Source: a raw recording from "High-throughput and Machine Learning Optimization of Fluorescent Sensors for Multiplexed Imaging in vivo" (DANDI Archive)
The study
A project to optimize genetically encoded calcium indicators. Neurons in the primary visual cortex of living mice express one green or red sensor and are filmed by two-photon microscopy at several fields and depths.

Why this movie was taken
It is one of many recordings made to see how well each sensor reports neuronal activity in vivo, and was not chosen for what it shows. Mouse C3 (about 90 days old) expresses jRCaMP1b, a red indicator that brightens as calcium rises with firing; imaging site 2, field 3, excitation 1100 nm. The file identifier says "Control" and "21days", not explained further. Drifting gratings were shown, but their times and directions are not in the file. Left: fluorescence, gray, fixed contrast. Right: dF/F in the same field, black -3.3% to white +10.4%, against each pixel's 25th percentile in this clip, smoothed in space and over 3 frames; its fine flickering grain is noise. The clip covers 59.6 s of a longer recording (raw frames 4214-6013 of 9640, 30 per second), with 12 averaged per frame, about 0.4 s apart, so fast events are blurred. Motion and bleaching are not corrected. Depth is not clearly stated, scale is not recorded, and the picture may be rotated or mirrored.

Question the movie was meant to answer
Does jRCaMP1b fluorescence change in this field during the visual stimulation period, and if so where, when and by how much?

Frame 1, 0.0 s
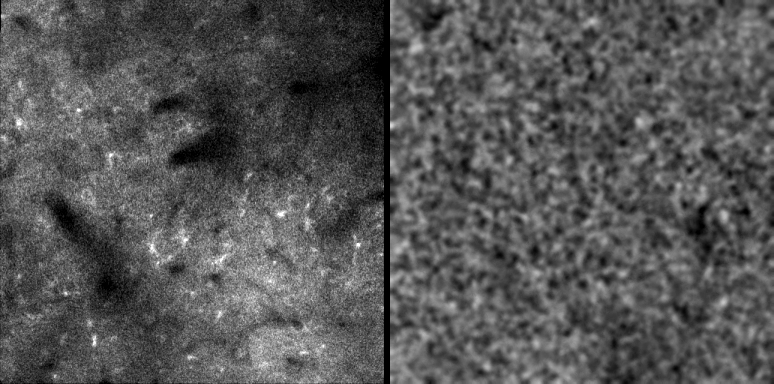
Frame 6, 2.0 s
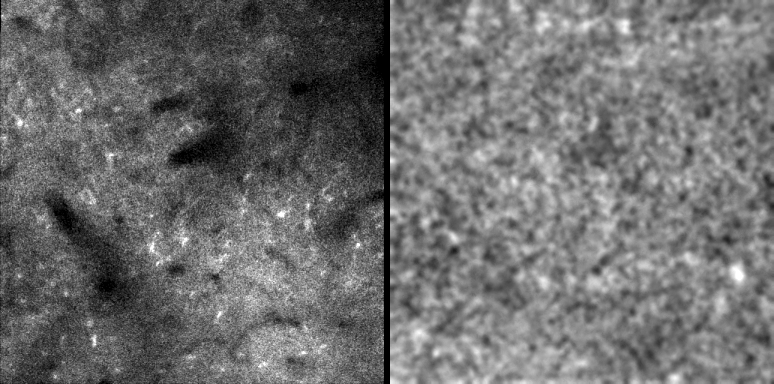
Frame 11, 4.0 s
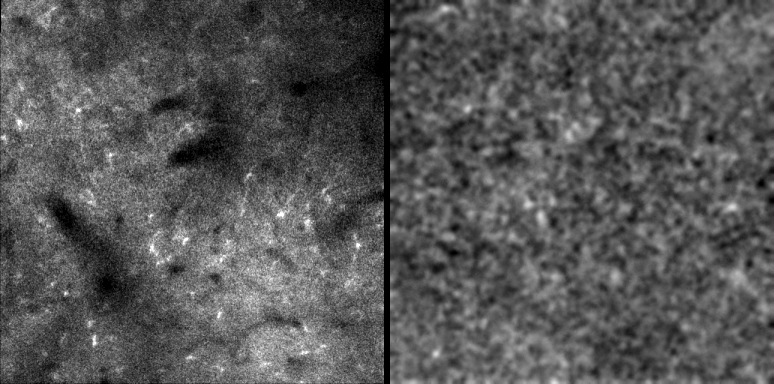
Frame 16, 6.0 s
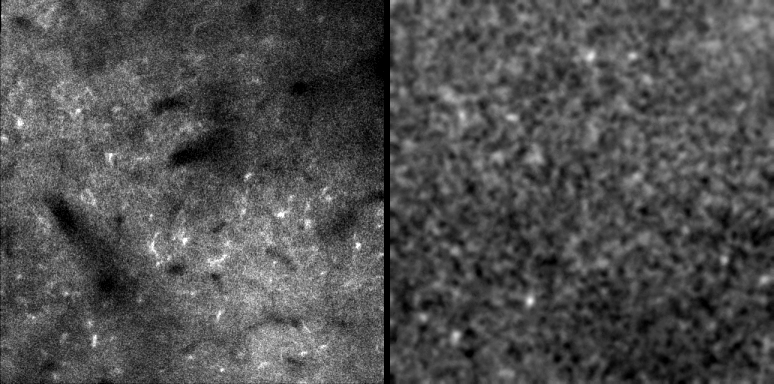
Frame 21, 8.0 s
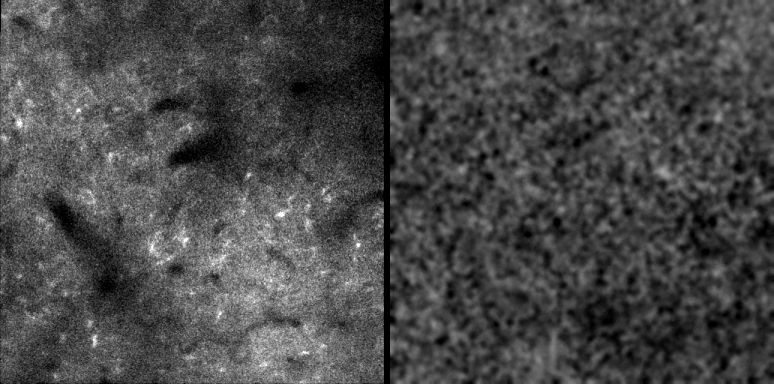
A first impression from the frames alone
The pattern of active tissue in high phases recurs after four cycles (32 s). Seen: sites against the oblique vessel and beside the lateral puncta are active in the first high phase (0.4-4 s) and again at 32-37 s. A site at the puncta cluster is also bright at 3.2 s and at 34.0-36.4 s. An upper-edge site is bright at 24.8-28.4 and 56.8-59.6 s. The notes report that the neuropil pattern matches best at this spacing and not in low phases. Known: many V1 neurons respond to opposite directions of one orientation. Inference: if eight directions ran in 45-degree steps, parts of the neuropil and these sites carry orientation preference, although mouse V1 has no large orientation columns. The clip holds only one repeat of each pair.

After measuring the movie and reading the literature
Many active spots repeat every fourth visual stimulus
In a living mouse's visual cortex, about a third of the spots that light up during one visual stimulus clearly light up again four stimuli (32 seconds) later, which fits moving stripes stepped in order through eight directions, although no record of the stimuli was available to prove it.

Two tests come first because they could not be run: alignment to a stimulus log, and comparison with an eight-trial repeat. Neither exists in these clips, so the direction order and the orientation tuning below are inferred.

This field of jRCaMP1b-labelled visual cortex brightens as a whole every 8.0 s with no measurable motion. Counted in raw frames, the response starts near the middle of each 240-frame block in six of six movies, giving 40 trials per recording. That matches the published design for these sensors: 4 s blank, 4 s grating, eight directions, five repeats, 320 s (PMC4846379).

The first reader saw active places recur four trials later. They do, for a minority of sites well above chance. In this movie the trial four away is second best at 37 of 87 compact sites (chance 12.4) and exceeds z = 3 at 32 of 87, against 15% in other trials (permutation p about 0.01). Over six movies it is second best at 263 of 718 (chance about 118). Most sites, 55 of 87 here, do not clearly repeat; the oblique-vessel site also fires in a third trial, and (303,137) fires mainly between stimuli.

Whole maps agree. All 15 lag-4 pairs from six fields exceed their movie's median at other lags. The pooled contrast against lags 3 and 5 is 0.23 (p = 0.0001), 0.25 in the five other movies alone, and 0.005 in blanks (p = 0.46). The resemblance is relative: this movie's own lag-4 correlations are slightly negative after mean removal. Some filter settings gave no significant result in this movie (p = 0.06-0.17).

With active spots, bright structures and vessels masked, the neuropil still shows the effect over six movies (0.124; 0.130 with a wider mask; both p = 0.0002) and not in blanks. In this movie alone it is only suggestive (p = 0.095), which is why the reader's interpretation is rated partly supported.

The ordinary reading is an ordered sequence in which trials four apart share an orientation with opposite motion. A four-orientation sequence, with lag 4 the identical stimulus, is not excluded. The low lag-5 correlation does not fit simple orientation tuning, on few pairs. Drift, light leak and global gain are disfavoured; the display processing cannot create a 32 s recurrence, since the statistics use the fluorescence panel.

Little is new. Tuned responses with these sensors are published (PMC4846379), and neuropil patches are known to discriminate gratings (PMC5519560). What may be left is neuropil recurrence for presumed opposite directions with red sensors, to be checked on all 40 trials, where lag 8 should equal or exceed lag 4.

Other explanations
1. Four orientations in 45-degree steps repeated ten times, lag 4 being the identical stimulus: not excluded by the clips; about 10%. The published eight-direction design argues against it.
2. Random order with chance matches: rejected by permutation over six movies, p = 0.0001, and over the five others alone; under 1%.
3. Drift, bleaching or motion: would favour neighbouring trials and appear in blanks; neither is seen; under 1%.
4. Processing: all statistics use the left, fluorescence panel, so the 25th-percentile baseline, the 3-frame mean and the dF/F scaling of the right panel cannot create them. The 12-frame average, resizing and 8-bit fixed contrast act alike on every trial and have no 32 s period. Subtracting both flanking blanks did bias results and was dropped. Excerpting limits the count to 2-3 pairs per movie; it cannot create the lag.
5. Monitor light leak or global gain: neuropil effect survives regression of the mean map, and different sites respond on different trials; under 2%.
6. Spontaneous 32 s rhythm: not expected to lock to trials in six movies and vanish in blanks; under 1%.
7. Neuropil effect as scattered light from tuned cells: a wider mask does not weaken it (0.124 to 0.130), but out-of-plane light is untested; about 35% of the neuropil component.

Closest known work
Nearest: PMC4846379 (opened in passages), Dana et al. 2016. Same: both sensors, mouse V1, 40-trial grating design; orientation-tuned cell responses stable across trials. Differs: cell ROIs after neuropil subtraction, no comparison of maps by trial spacing; order not stated in the passages read.
PMC5519560 (opened in passages): mouse V1 neuropil patches discriminate orthogonal gratings even at 100 um radius and more. Differs: OGB and GCaMP6s, two orthogonal directions only.
PMC4974656 (opened in passages): weak clustering of cell tuning, length constant about 38 um.
PMC5078743 (opened in passages): weak minicolumn-scale clustering of orientation preference.
Left as new: at most, neuropil recurrence for presumed opposite directions with red sensors; the tuned-site result is known in kind.

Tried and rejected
Results against or weak:
- Map contrast not significant in main at 8 px (p = 0.12) or 3-12 px band-pass (p = 0.064), nor in rec_16245578 at those settings (p = 0.11, 0.24).
- Both-flank subtraction: main lag-4 p = 0.17 at 3 px; pooled fine band-pass p = 0.28; its sham gave spurious p near 0.01 because blanks were shared. Replaced by preceding-blank subtraction.
- Neuropil without blank subtraction is weaker: p = 0.025, or 0.012 with the wider mask.
- First site test in main (seven trials, few peaks): 0.138 at lag 4 against 0.144 at lag 5. The eight-trial version was made after seeing it; the same code on the five other movies is the independent test, and one of five misses p < 0.05.
- The binomial p of a check assumes independent sites and is not used.
- Four orientations against eight directions: not separable with one repeat per pair.

